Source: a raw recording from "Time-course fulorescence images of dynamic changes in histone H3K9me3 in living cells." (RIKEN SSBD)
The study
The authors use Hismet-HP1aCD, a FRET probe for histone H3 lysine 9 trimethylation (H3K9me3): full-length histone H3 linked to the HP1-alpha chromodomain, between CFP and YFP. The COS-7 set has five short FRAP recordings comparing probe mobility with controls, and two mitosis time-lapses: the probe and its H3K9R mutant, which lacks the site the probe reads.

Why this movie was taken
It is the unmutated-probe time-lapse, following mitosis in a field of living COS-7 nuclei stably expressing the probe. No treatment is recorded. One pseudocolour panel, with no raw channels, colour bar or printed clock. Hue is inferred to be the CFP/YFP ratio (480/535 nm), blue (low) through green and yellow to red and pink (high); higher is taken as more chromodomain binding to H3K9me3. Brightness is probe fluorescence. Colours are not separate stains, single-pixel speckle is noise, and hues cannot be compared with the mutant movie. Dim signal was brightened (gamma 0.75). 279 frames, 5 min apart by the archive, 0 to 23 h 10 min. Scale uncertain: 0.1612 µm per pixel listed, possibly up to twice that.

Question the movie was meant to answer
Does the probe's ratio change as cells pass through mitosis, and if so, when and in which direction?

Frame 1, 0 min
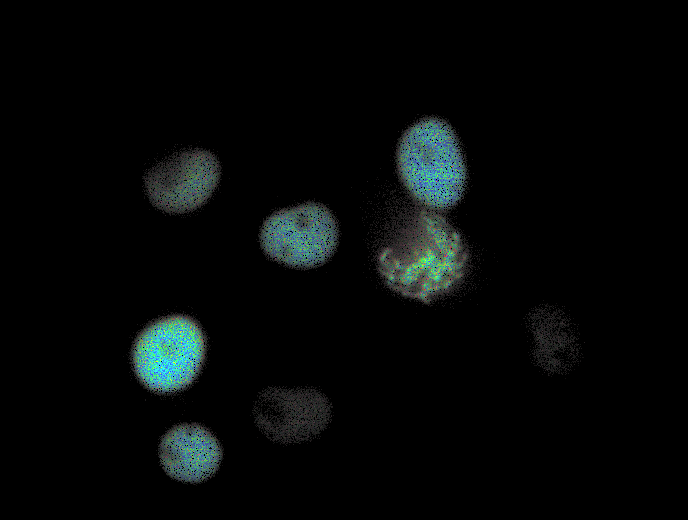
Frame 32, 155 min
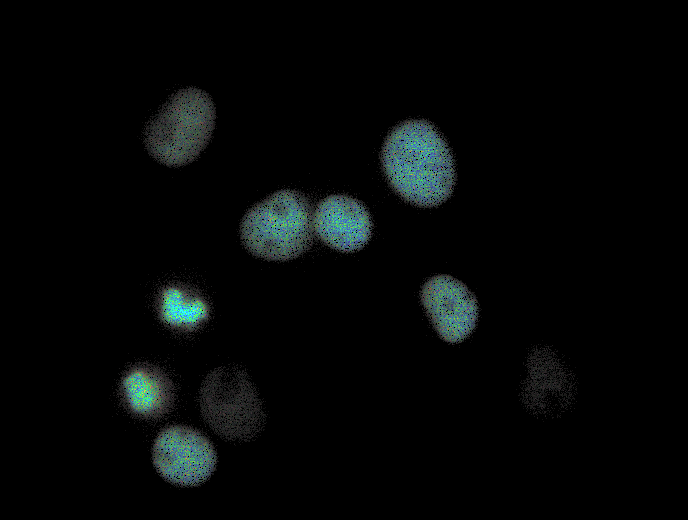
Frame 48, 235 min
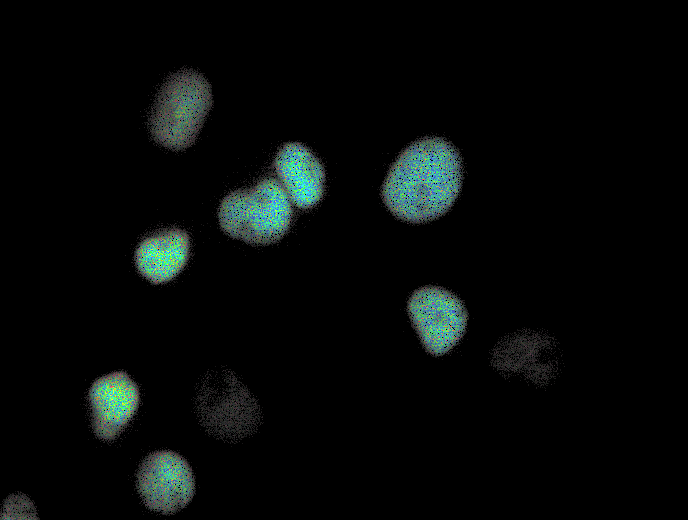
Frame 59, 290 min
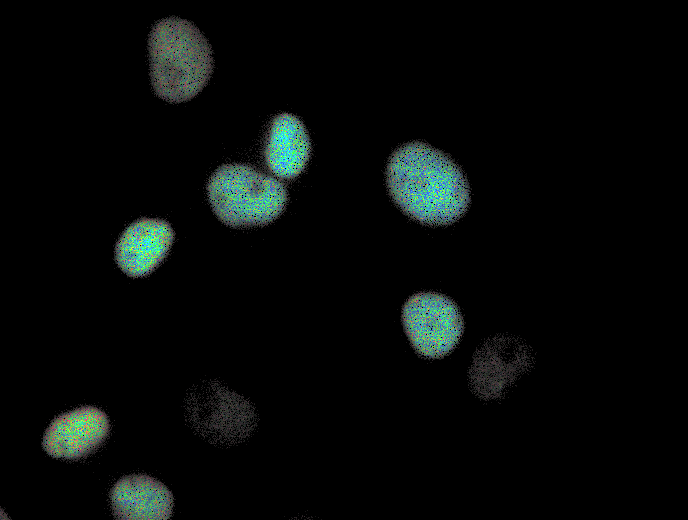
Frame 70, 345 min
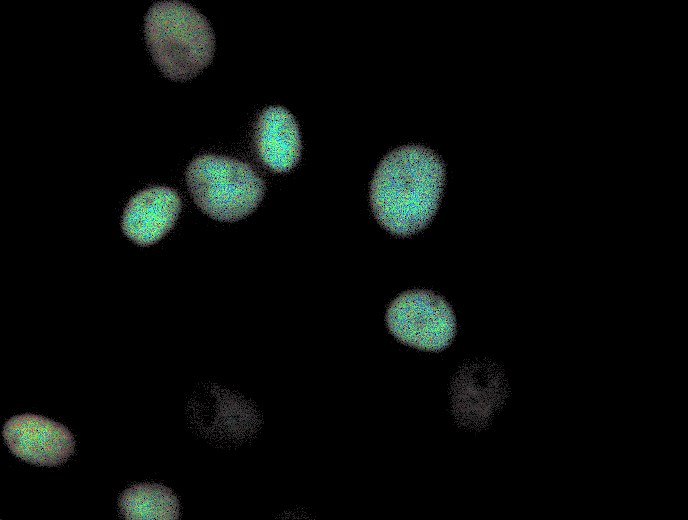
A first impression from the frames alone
The raised ratio ends at or just after sister separation in three cells, as if tied to mitotic exit. Seen: plates stay raised throughout and the ratio falls only as or just after sisters part; in the large cell the sets at 830 min are already apart and still raised, then low by 840-845. The chromosomes are still compact. Known: separation coincides with APC/C activation, Cdk1 loss and Aurora B leaving chromosomes. Inference: the state may be held by Cdk1 or another mitotic kinase and reversed by phosphatase, rather than by a slow histone mark. The delay in the large cell suggests that the trigger is after cohesin cleavage, not separation itself.

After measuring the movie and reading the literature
H3K9me3 probe signal drops as sister chromosomes separate
In three of three measurable dividing cells in one movie, a sensor for a silencing mark on histones stays raised on the lined-up chromosomes and drops within 5 to 15 minutes of the last frame in which they are still together, a pattern the source paper is already reported to describe.

What cannot be tested comes first. The proposed trigger needs metaphase arrest, forced exit, enzyme perturbation and an S10A probe; none is in this dataset. What follows concerns timing and K9 dependence only.

In 3 of 3 measurable divisions (6 of 6 sister sets) the ratio stays raised on the metaphase plate and drops as, or soon after, the sets part. In brightness-matched pixels the index goes 79, 64, 36 in the first cell (frames 10-12), 141, 79, 64 in the bright cell (29-31), and 178 to 115 in the large cell (168-169). Chromosomes are still compact. A delay after visible separation is seen in 2 of 3 cells; the first cell has already fallen in its first separated frame. With 5-min sampling, 'after cohesin cleavage rather than separation' is a suggestion.

It is the second fall. In the two cells seen from interphase, the ratio jumps in the intact nucleus, drops partly around condensation, holds through metaphase and drops again.

Could the pseudocolour display or averaging make it? Probably not: eroded cores fall as well, neighbours show no lasting step, and interphase index hardly follows brightness. Against this, the dimmer sister falls less in its brightest pixels, and most neighbours of the large cell dip 3-13 points at frame 169. The files are ratio pictures without raw channels, so background subtraction cannot be checked; the baseline drifts up over hours.

The K9R movie gives 1 division, without the fall: 74-108 in frames 28-33, 134 at first clear separation, 177 fifteen minutes later, with neighbours steady. This suggests that the fall needs lysine 9, and that an opposite K9-independent change exists. One cell, with a different colour scale, cannot establish either.

The simplest kinase story has a sign problem: S10 phosphorylation weakens chromodomain binding (reported for an MPP8 sensor), so its removal should raise the ratio. Demethylation is an untested alternative; KDM4C is on chromatin from prometaphase to telophase.

The source paper could not be opened. An opened review says its ratio rises from G2 to prophase, then decreases stepwise from prometaphase to anaphase. That covers the observation. Other reports conflict: another HP1-based sensor falls in G2, ES-cell staining shows little early and more in telophase, and HeLa staining finds H3K9me3 with H3S10p at each phase.

Verdict: a real second step in these three COS-7 cells, already reported by the authors. At most the per-cell lag is new, and its cause is open.

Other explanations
(a) Demethylation of K9 at anaphase. For: K9 dependence; KDM4C is on mitotic chromatin from prometaphase to telophase and its overexpression lowers mitotic H3K9me3. Against: its presence from prometaphase does not time an anaphase switch. About 0.3; untested.
(b) S10 phosphorylation ejecting the chromodomain. Could fit the first fall, but S10 dephosphorylation at exit should favour rebinding and RAISE the ratio (inference from known phospho-methyl logic). As sole cause of the anaphase fall about 0.1; untested.
(c) K9-independent probe change at exit (compaction, intermolecular FRET, probe phosphorylation). For: the K9R probe also changes at exit. Against: opposite sign in that 1 cell. About 0.15 as main cause.
(d) Display, focus, saturation, bleaching or averaging. Against: fall in cores and unclipped pixels, steady neighbours, index nearly independent of brightness in three nuclei, two parts of the day. For: dimmer sisters fall less; small neighbour dip at frame 169. Clipping could distort the bright cell's G2 peak (0.33 clipped) but not the large cell's (0.00). About 0.07.
(e) Separation itself as instant trigger. Against: 2 of 3 cells are still raised when apart. For: cell 1 has fallen in its first separated frame; a slow process started by separation would fit all three. 5-min sampling cannot decide. About 0.1.
The probabilities overlap and are not meant to sum to 1.

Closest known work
Nearest opened: PMC9409072, a review reporting this probe's G2-prophase rise and stepwise fall from prometaphase to anaphase. Same probe and pattern. Left as possibly new: only the per-cell lag (first, second, third separated frame in 3 cells); no mechanism. It also summarises Peng et al. 2018 (not opened), an HP1-based FRET sensor whose H3K9me3 signal falls in G2: different early direction.
PMC10602519 (opened): H3K9me3 co-stains with H3S10p at each mitotic phase; H3K9me2 falls in prophase/metaphase and returns at anaphase/telophase. Fixed HeLa S3.
PMC4041427 (opened): KDM4C on chromatin prometaphase to telophase; candidate eraser, no anaphase timing.
PMC9224986 (opened): H3K9me3 barely detectable early in mitosis, around chromosomes in telophase; opposite direction, fixed ES cells.
PMC13159125 (opened): Suv39h1-driven H3K9me3 accumulation early in mitosis; agrees with the raised state, not its loss.
PMC10040841 (opened): Aurora B kinetochore substrates lose phosphorylation with distance from the midzone; a timing model, not K9.
PMC11368889 (opened): MPP8 sensor loses affinity for H3K9me3 when S10 is phosphorylated; bears on rival (b).
PMC13115453 (opened) and PMC13278876 (opened): no Hismet result found.

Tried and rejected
Brightness/clipping as cause: rejected by matched pixels, brightness bins and eroded cores, and interphase nuclei with changing brightness, though dimmer sisters fall less in their brightest pixels. Edge mixing: rejected, cores fall too. Field-wide drift: neighbours followed for all three events and the K9R event; only a 3-13 dip at frame 169 in most of the large cell's neighbours. Common separation-distance threshold: inconsistent (cell 1 falling at 60 px, large cell raised at 68 px), though size and tilt are uncontrolled. Faint fourth division: too dim. Post-exit undershoot as a rule: clear in 1 of 3. Spliced frames: none.

